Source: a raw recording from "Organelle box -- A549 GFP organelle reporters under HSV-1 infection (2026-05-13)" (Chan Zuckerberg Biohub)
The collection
Live A549 human lung adenocarcinoma cells, each well carrying one GFP-tagged organelle marker, are filmed uninfected or with mCherry-tagged herpes simplex virus 1 (HSV-1) at MOI 3. The collection allows organelles to be compared with and without virus. For this marker there are 16 infected fields (C4) and 9 uninfected fields (D4); fields of one well may overlap and are not independent replicates.

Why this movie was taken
It is one infected field of the EEA1 set, not chosen for what it shows. Top left: GFP-EEA1, a marker for early endosomes, as a maximum projection that may not span the cells' whole depth. Top right: label-free phase, reconstructed from brightfield, one plane. Bottom left: viral mCherry, which fills infected cells, one plane. Bottom right: Hoechst (DNA), one plane. Spinning-disk confocal; 8 frames, at 0, 3, 6, 9, 12, 15, 18 and 21 h after virus was added; 0.352 µm per pixel. Cells can move, divide or detach unseen between frames. Fluorescence is reduced in size and shown at fixed contrast with gamma 0.7; the brightest parts can saturate. Bleaching, drift and focus are uncorrected.

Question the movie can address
How do the EEA1 signal, viral mCherry, nuclei and cell shape each behave over 21 h after virus is added, and does this differ between cells?

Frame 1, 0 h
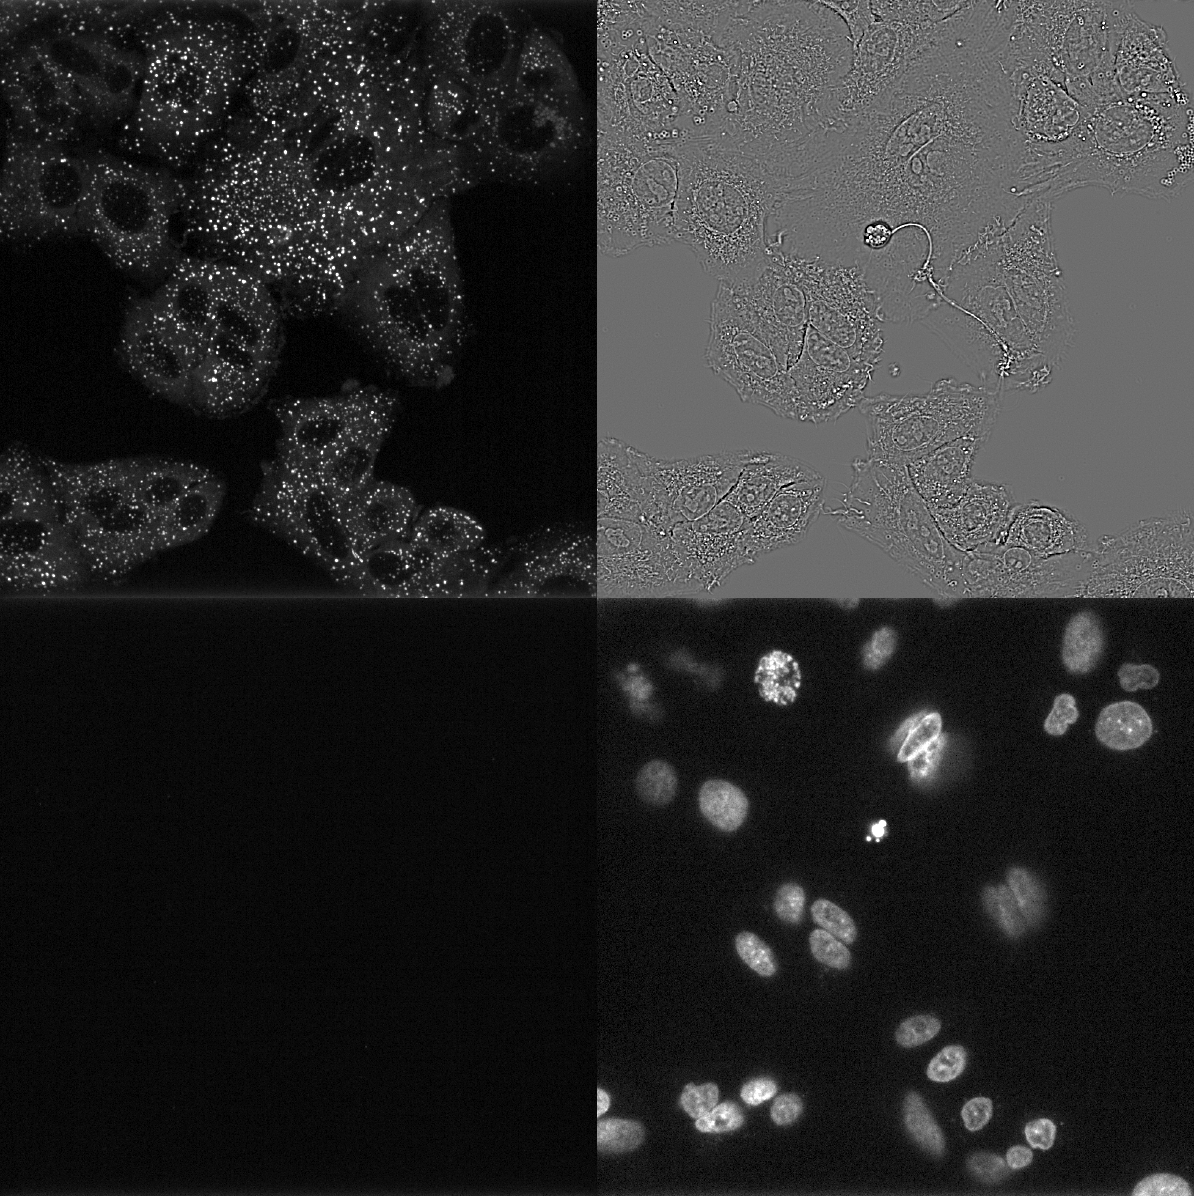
These A549 cells sort what they internalise through early endosomes. Rab5-GTP and the lipid PI3P recruit EEA1 to these vesicles, where it tethers them for fusion before cargo recycles or moves on toward lysosomes. GFP-EEA1 therefore reports membrane-bound EEA1 as puncta and unbound protein as cytosolic haze. HSV-1 enters by fusing at the plasma membrane or after uptake, depending on cell type. It then expresses its genes and copies its DNA in the nucleus, and later wraps its capsids in membranes derived from the trans-Golgi network and endosomes. The experiment asks whether the early endosomes hold their number and position as that programme takes over.

At 0 h the cells show no sign of viral expression: mCherry is at background, as expected before viral genes have been read. The cells lie spread in flat islands, with EEA1 puncta scattered through the cytoplasm and excluded from nuclei. They already differ, since one very broad cell carries far more bright puncta than its neighbours, perhaps from size or higher expression. Most nuclei are smooth ovals, but the broad cell has bright-rimmed, overlapping nuclear profiles, another nucleus has coarsely clumped chromatin, possibly early prophase, and a small rounded body with condensed, fragmented DNA is probably an apoptotic remnant. All three predate any viral effect, so later rims and damage must be judged against this baseline.

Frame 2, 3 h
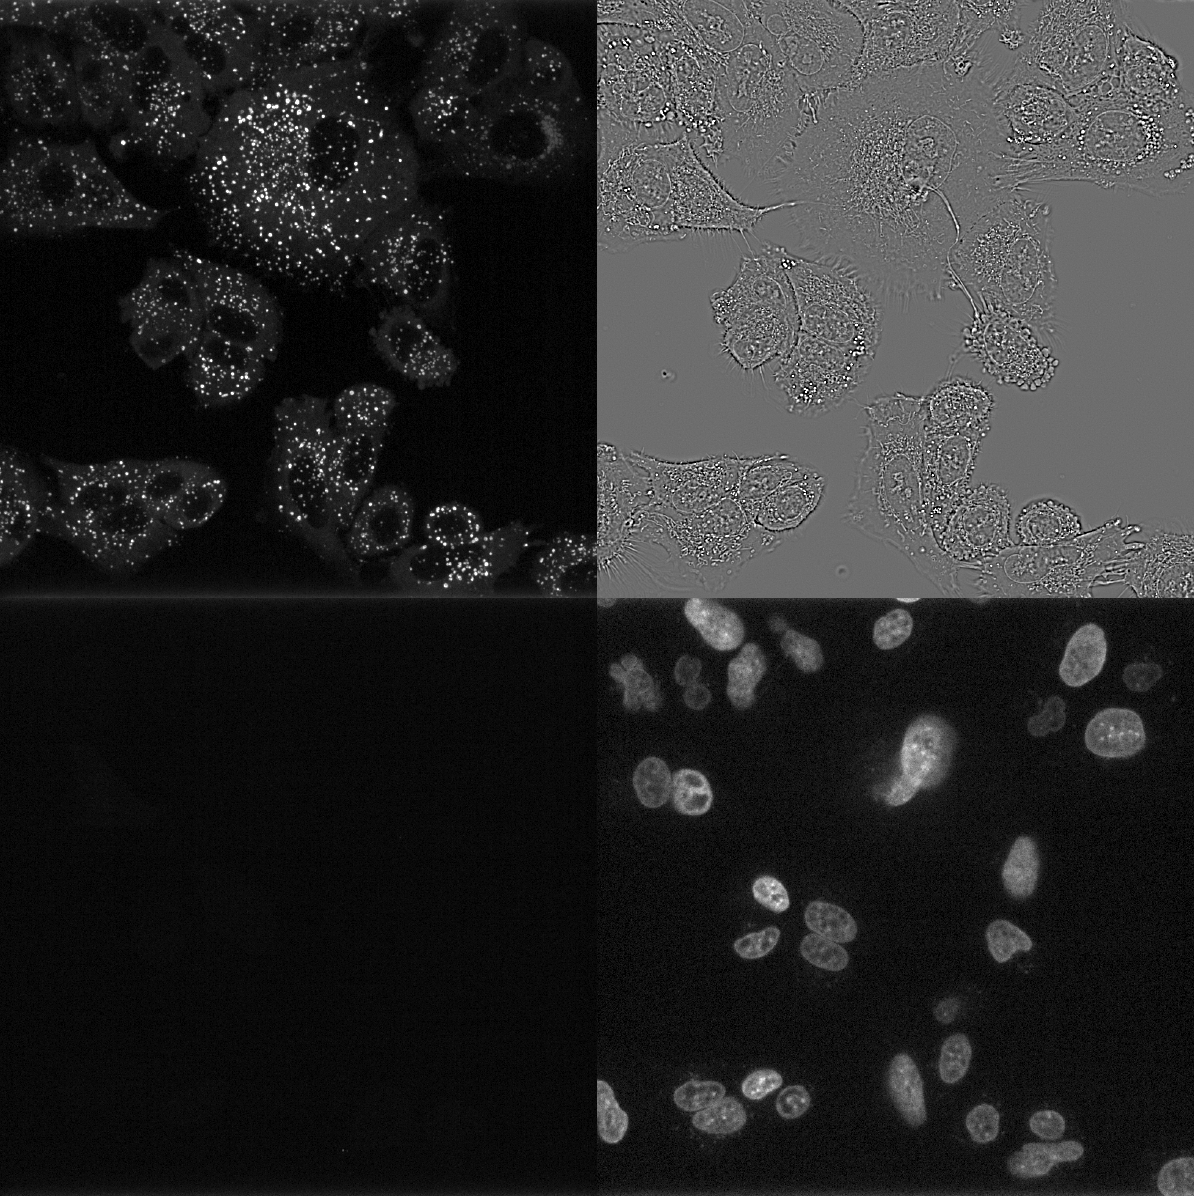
The cells have reorganised their early endosomes as viral expression is only just beginning: mCherry is barely above background in about six cells and undetectable in the rest. In many cells EEA1 now marks fewer, brighter and slightly larger puncta, falling from about 65 to 48 per 1000 µm² of cell, with less fine speckle between them. Uninfected cells keep about 65 over the same interval, so a routine medium change is an unlikely cause. In the very broad cell the puncta crowd on one side of the nucleus, leaving much of the opposite cytoplasm sparse. Homotypic fusion, dynein-driven inward transport and virus uptake could each produce this; elsewhere early endosomes gather beside the nucleus as HSV-1 moves from early to late expression (PMC7948757).

Several margins have pulled in, leaving fine retraction fibres, whereas uninfected cells stay spread. A compact cell covered in blebs now sits apart below the broad one, so its cortex is probably contracting hard. One nucleus near the left edge shows large DNA-poor areas. Its cell has the strongest of the faint mCherry signals, which favours early replication compartments over nucleoli, although focus also differs. The clumped nucleus is no longer recognisable and more nuclei lie nearby, compatible with division or cells moving in.

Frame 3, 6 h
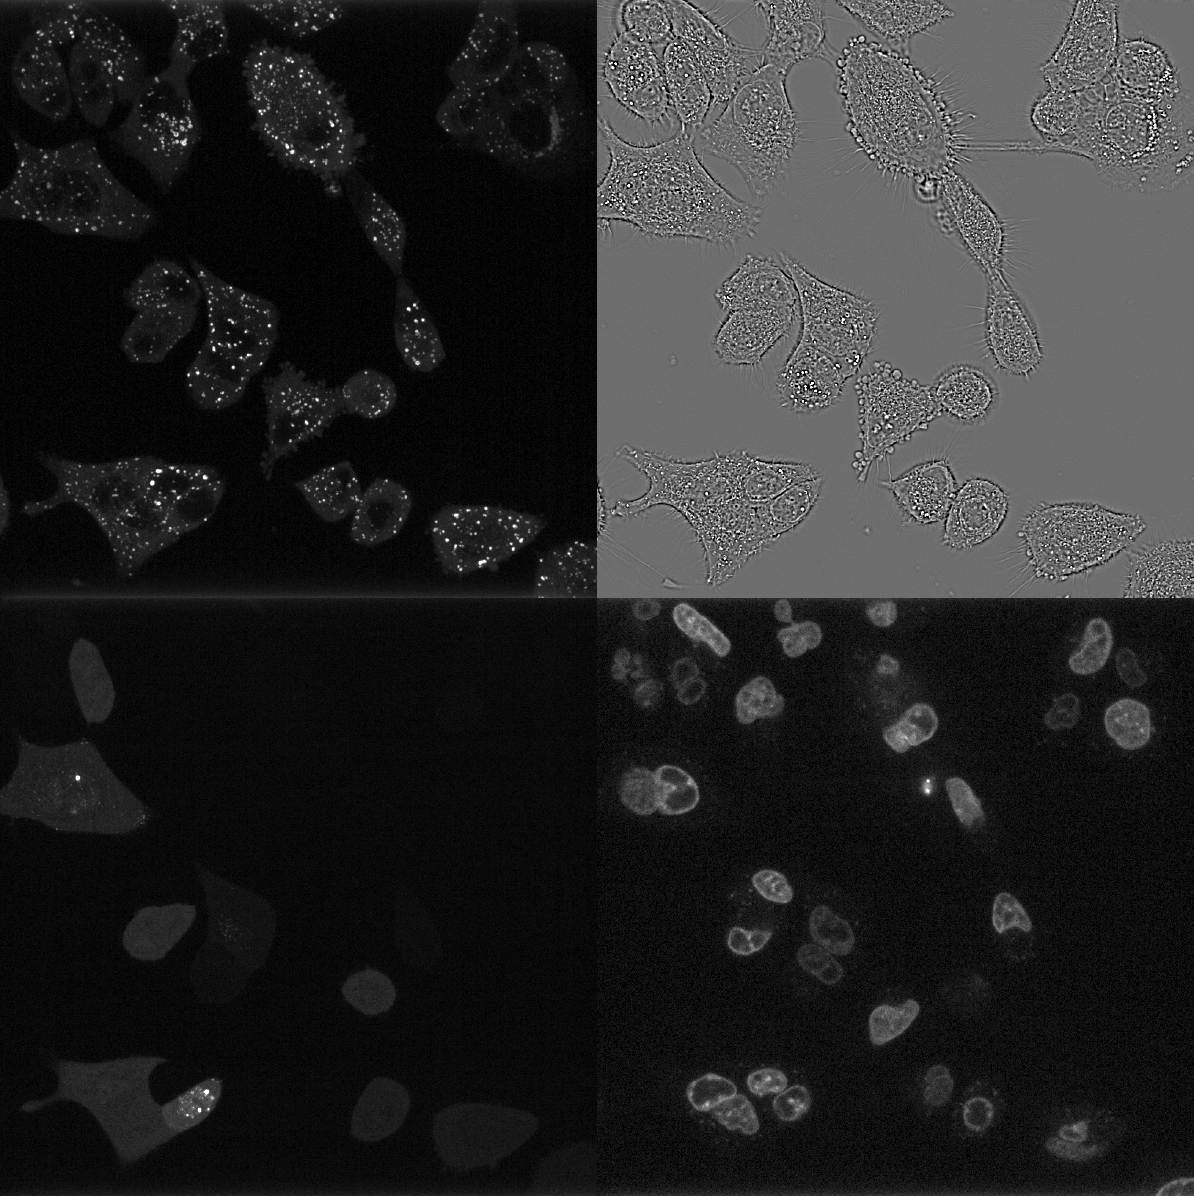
HSV-1 gene expression is now established, but unevenly. mCherry fills some cells and not others, including cells in the same island. Differences in virus dose, entry time or cell state could all cause this; in other HSV-1 infections onset varies between cells by more than 3 h (PMC5671993).

The left-edge nucleus with DNA-poor areas has enlarged them and pushed its chromatin into a thin rim. It lies in an mCherry-positive cell, which strengthens the reading of viral replication compartments, and several other mCherry-positive cells have similar nuclei. The broad cell, probably now the oval one, has a DNA-poor nuclear area but no mCherry; it had rimmed profiles at 0 h, so this need not be viral.

Cells have retracted further, reporter-positive or not, leaving gaps and retraction fibres, probably through weakened adhesion and raised contractility; uninfected cells remain spread. Two cells without mCherry, the oval one and a rough triangular one, are now fringed with blebs, while the cell that blebbed at 3 h has smoothed, so blebbing can be reversible. EEA1 still marks discrete puncta in strongly mCherry-positive cells, but their density is about half that at 0 h, unlike in uninfected cells. The formerly broad cell's puncta look dimmer and no longer crowd on one side. Condensed DNA in a rounded body beside it probably marks the remnant seen at 0 h.

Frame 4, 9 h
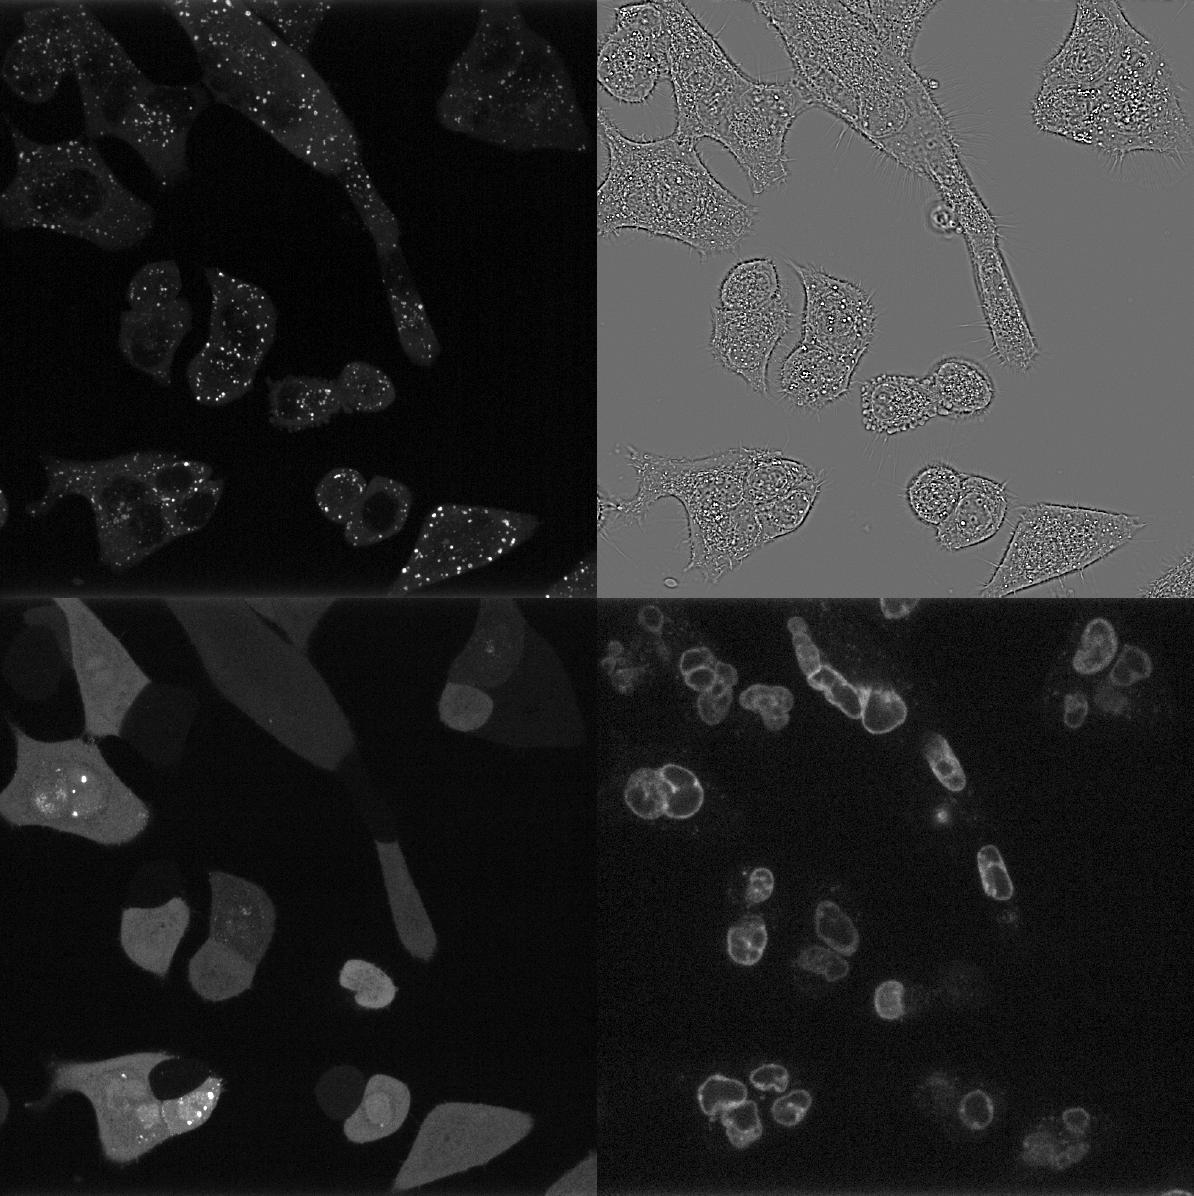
HSV-1 gene expression has spread and strengthened: cells positive at 6 h carry more mCherry, and several that were dark now express it, including the formerly broad cell. Delayed expression or secondary infection could explain the latecomers. Sharp mCherry steps persist between touching cells, arguing that those pairs have not fused. They also show that the long form leading from the broad cell is at least three cells end to end: the broad cell, a dark neck cell and a brighter tail cell.

More nuclei now confine Hoechst to thin rims, consistent with growing replication compartments displacing chromatin, as in other HSV-1 infections (PMC6832731). The broad cell, now elongated, contains a chain of rimmed nuclear profiles; a lobed nucleus, multinucleation or overlapping cells could explain this.

EEA1 puncta have dimmed most in the broad, tail and upper central cells, yet remain bright in the lower central and lower-right cells, both mCherry-positive. The strongly positive left-edge and lower-left cells, already dim at 6 h, change little. Endosome change therefore does not simply track mCherry. Uninfected cells keep their puncta, so bleaching alone cannot account for the loss.

Shape responses diverge: the broad cell has lost its blebs and respread as a smooth, elongated cell, whereas the triangular cell, still without mCherry, has drawn in and keeps blebbing.

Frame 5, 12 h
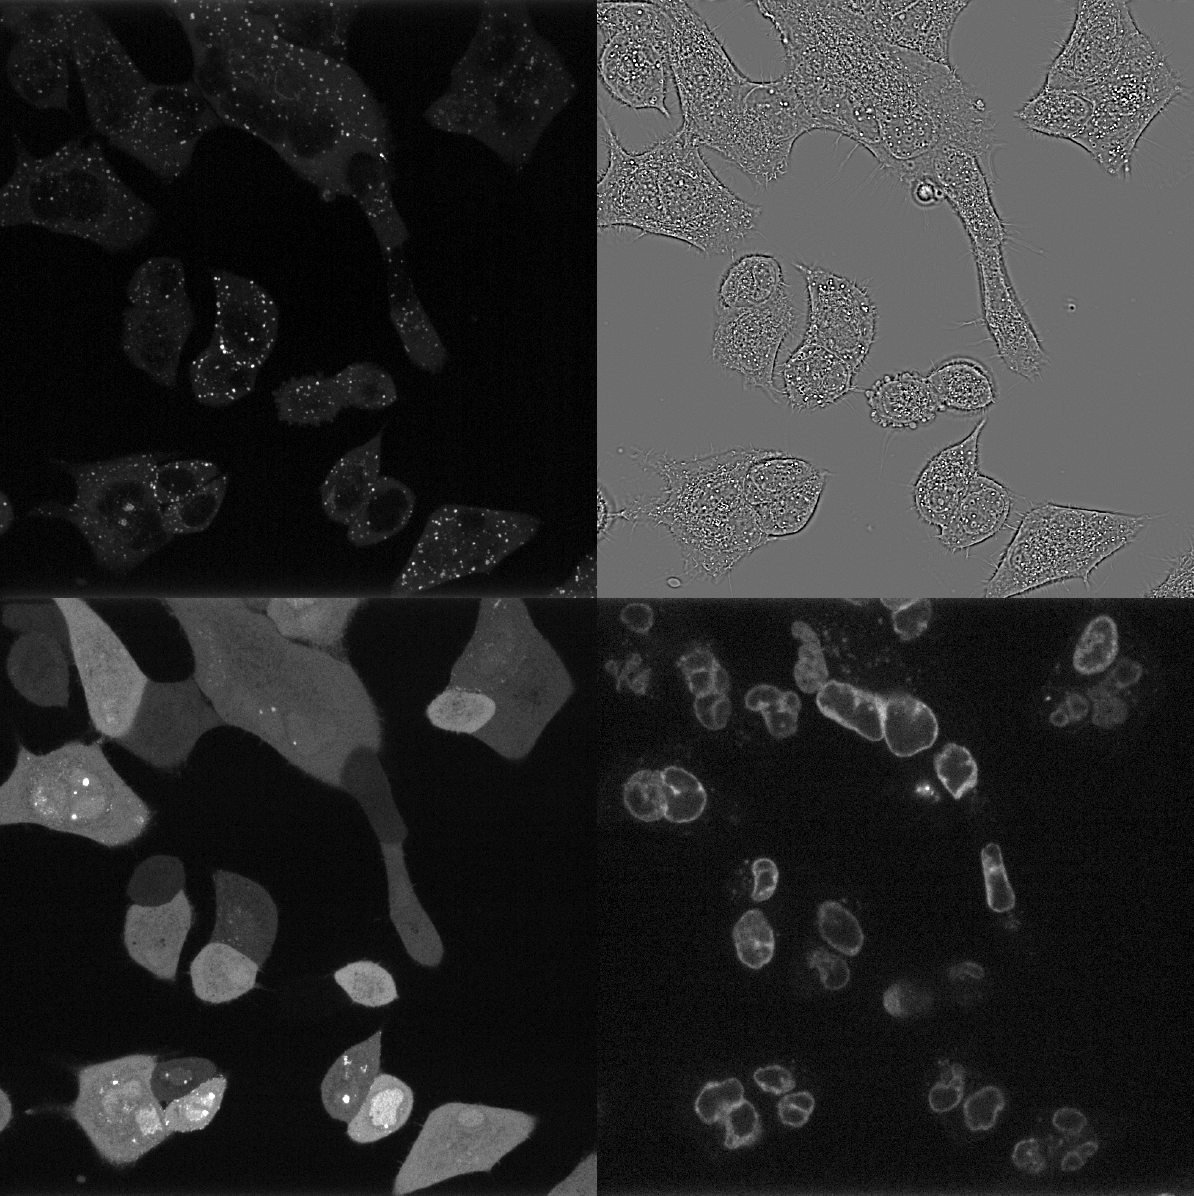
HSV-1 expression now reaches nearly every cell in the field, and brighter mCherry in cells that were dark or faint at 9 h fits staggered onset. The latest to start may be secondary infections. Levels still step sharply between touching cells, including the broad, neck and tail cells.

The broad cell's rimmed nuclear profiles have enlarged, probably as replication compartments expand, while its body has widened again. One lower-middle cell has extended a point and gained mCherry foci, so expression need not mean rounding.

The rounded cell that has blebbed since 6 h is still blebbing, and its Hoechst is compact on one side, although it may be partly out of the single plane. It now shows a first trace of mCherry. Blebbing here is therefore more likely sustained cortical contraction in a late-starting infection than proof of early death, since the broad and tail cells bled the same way and recovered.

EEA1 puncta have dimmed in many cells, including this one, but remain bright in the central pair. Endosomal loss of EEA1 or focus could contribute; bleaching should be minor, because uninfected cells keep nearly all their puncta.

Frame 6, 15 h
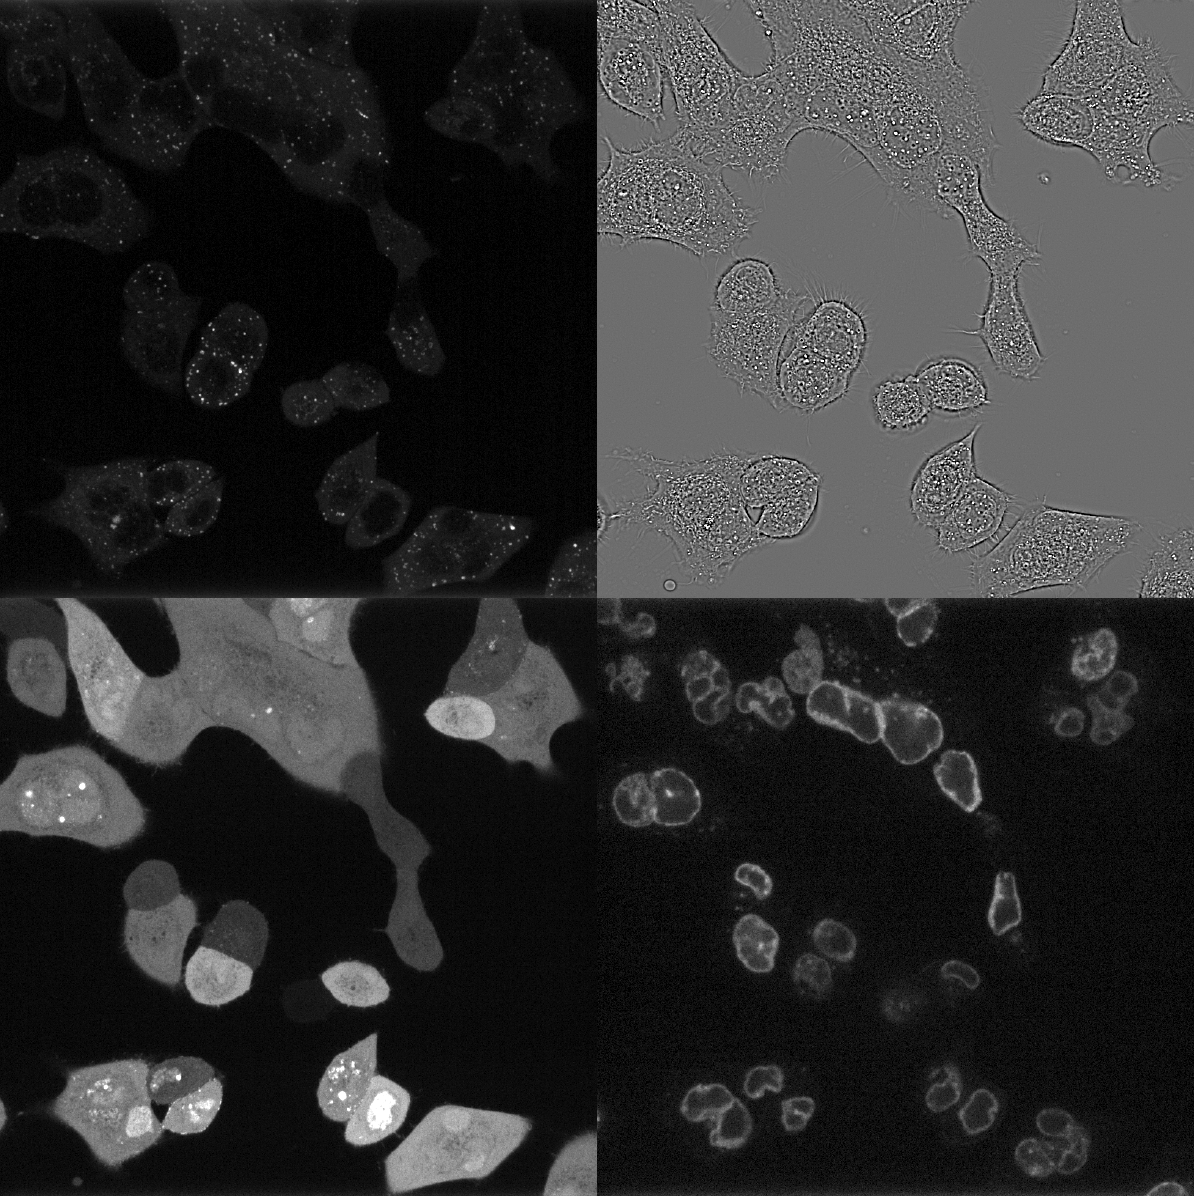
Late-starting cells are catching up with their neighbours in mCherry. The neck cell has doubled while the tail cell has stayed level, so their step has faded without the bright side losing signal. Mixing through a virus-induced fusion pore is possible, but the tail cell should then have dimmed unless its own synthesis made up the loss. The broad cell and its left neighbour now match because both rose, and a small upper-left cell outside that group rose similarly, so parallel expression is the simpler reading. Other HSV-1 strains form syncytia through viral glycoproteins. The central pair and right-hand group keep sharp steps.

The central pair has rounded into a compact oval, while the right-hand group still spreads. mCherry foci have multiplied in the pointed lower-middle cell, perhaps as virion or protein accumulations.

The blebbing cell has become smaller and smoother, with only small blebs left. Its Hoechst is weaker in the single plane, but mCherry has risen severalfold from a trace and EEA1 puncta remain, so it is still making protein rather than lysing.

EEA1 has dimmed across most cells, now including the central pair, and the field has about 25 puncta per 1000 µm² against about 66 in uninfected cells. Reduced host protein synthesis or loss of EEA1 from endosomes could contribute more than bleaching; discrete puncta persist.

